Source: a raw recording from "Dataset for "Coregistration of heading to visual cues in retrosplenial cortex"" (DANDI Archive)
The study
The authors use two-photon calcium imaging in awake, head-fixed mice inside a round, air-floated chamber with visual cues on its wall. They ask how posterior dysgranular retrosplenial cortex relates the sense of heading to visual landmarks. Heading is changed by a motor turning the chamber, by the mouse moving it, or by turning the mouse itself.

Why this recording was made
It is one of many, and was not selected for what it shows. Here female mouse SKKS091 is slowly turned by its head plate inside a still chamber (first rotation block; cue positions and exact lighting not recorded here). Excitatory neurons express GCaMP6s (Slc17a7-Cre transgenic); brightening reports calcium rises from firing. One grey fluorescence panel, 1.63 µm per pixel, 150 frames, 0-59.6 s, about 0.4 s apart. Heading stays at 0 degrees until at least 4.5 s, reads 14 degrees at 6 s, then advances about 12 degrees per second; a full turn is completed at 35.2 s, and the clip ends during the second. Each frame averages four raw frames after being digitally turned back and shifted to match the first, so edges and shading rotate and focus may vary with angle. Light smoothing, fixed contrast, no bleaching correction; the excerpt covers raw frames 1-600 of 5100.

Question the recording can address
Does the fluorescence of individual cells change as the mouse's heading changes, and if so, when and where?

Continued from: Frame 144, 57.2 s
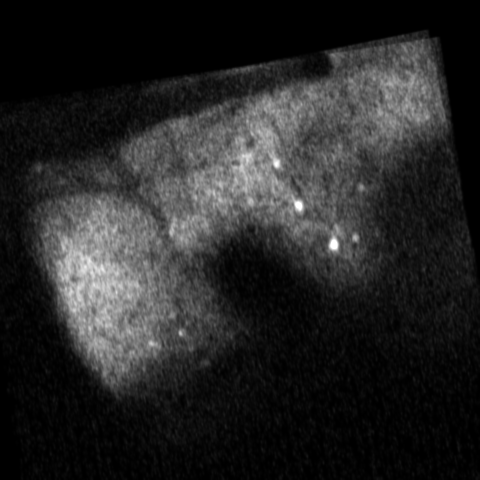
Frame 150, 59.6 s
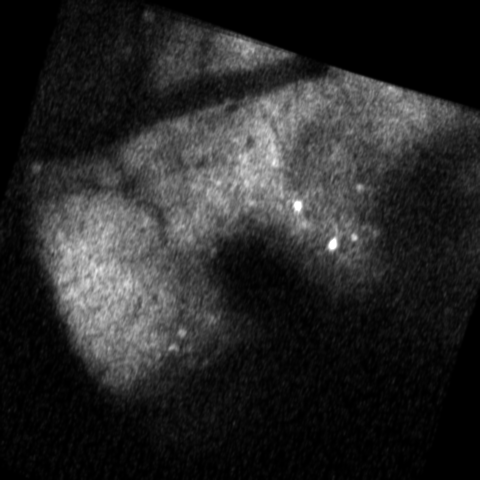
A few middle neurons change signal briefly around two steady cells as heading advances from about 264 degrees to near 280. A neuron beside the one raised since 52.8 s appears at 58.4 s, peaks at 58.8 s and is gone by 59.6 s. Two small cells flanking the persistently brightest neuron become distinct at about the same time and also wane. Brief shared input is possible, but a plane passing through these somata would look similar, since GCaMP6s seldom clears so fast.

The line's third member dims at 57.6-58.0 s, recovers by 58.4 s and nearly vanishes by 59.6 s, so its signal is unsteady. The cell at the shaded margin rebounds at 57.6 s before fading over about a second, a better candidate for falling activity.

None of the cells seen at these headings on the first turn can be found now, and thin vessels and bright, nearly cell-free neuropil have replaced them. The plane has probably moved toward the surface, so this is a different sample of tissue and not a failure of the same neurons to repeat. Individual signals do change as heading advances, but tuning cannot be tested on cells that are not imaged twice at one heading.

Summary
Retrosplenial cortex combines a heading signal, updated by the balance organs, with visual landmarks; turning the mouse engages both. While the mouse is still (0-4.4 s), activity is sparse and the cell pattern stable. At 5.2 s, as rotation starts, cells and neuropil brighten while other cells vanish, so onset firing, arousal and a jump of the imaging plane are mixed. Through the first turn, visible neurons replace one another: a middle cluster flares at 8.8 s, and a row beyond the vessel's dark end appears by 15-17 s.

From about 26 s the tissue is revisited in reverse. The row returns at 30-34 s from its inner end outward, the cells of 13-14 s return at 38-39 s, and the 8.8 s cluster returns at 42.4 s. The order follows time mirrored about 26 s, not heading, so the plane probably sank to a deepest point near 26 s and then rose. From 44 s vessel edges sharpen, thin vessels appear and somata become few, as expected nearer the surface.

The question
Fluorescence of individual cells does change as heading advances, in every part of the field, but most of that change is explained by focus. Of the bright cells of 6-20 s, about 56% regain at least half their brightness at the mirrored time, against 24% at the same heading one turn later, no better than random times (23%). When the chamber was turned around this same mouse, held still, the fine cell pattern persisted across 30 s (correlation 0.49, against 0.04 here). The cluster at 39.2 s, near 47 degrees, is not the cluster that flared at 47 degrees on the first turn.

Firing remains likely for the touching pair that changes while the mouse is still, and possible for the 8.8 s flare of soma, process and neuropil, which occurs while the cell pattern is fairly steady. Neither shows tuning. No set of neurons is imaged twice at one heading and one depth, so tuning, landmarks and elapsed time cannot be separated.

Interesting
1. The row is lit at 15-20 s and again from 30 s in reverse order, at headings from 120 to 350 degrees. A returning plane explains this better than two-peaked tuning, although cells with opposite preferred directions are known from rat retrosplenial work (described in PMC6055052). Confidence is high that depth contributes. A calcium-independent label and imaging of several depths would settle it.

2. One far-patch neuron is bright from about 10 to 17.6 s and weaker afterwards, yet is not seen clearly at 33-41 s when its neighbours return. It may have stopped firing, or a change of tilt may have missed it. Confidence is low. Repeated turns at a corrected depth would distinguish them.

3. One neuron stays bright from about 44 to 59.6 s over wide changes in heading and depth. It could fire tonically or have high resting fluorescence, perhaps from strong expression or a large soma. Its brightness is clear, its cause is not. Targeted electrical recording, or volumetric imaging with a structural label, would decide.

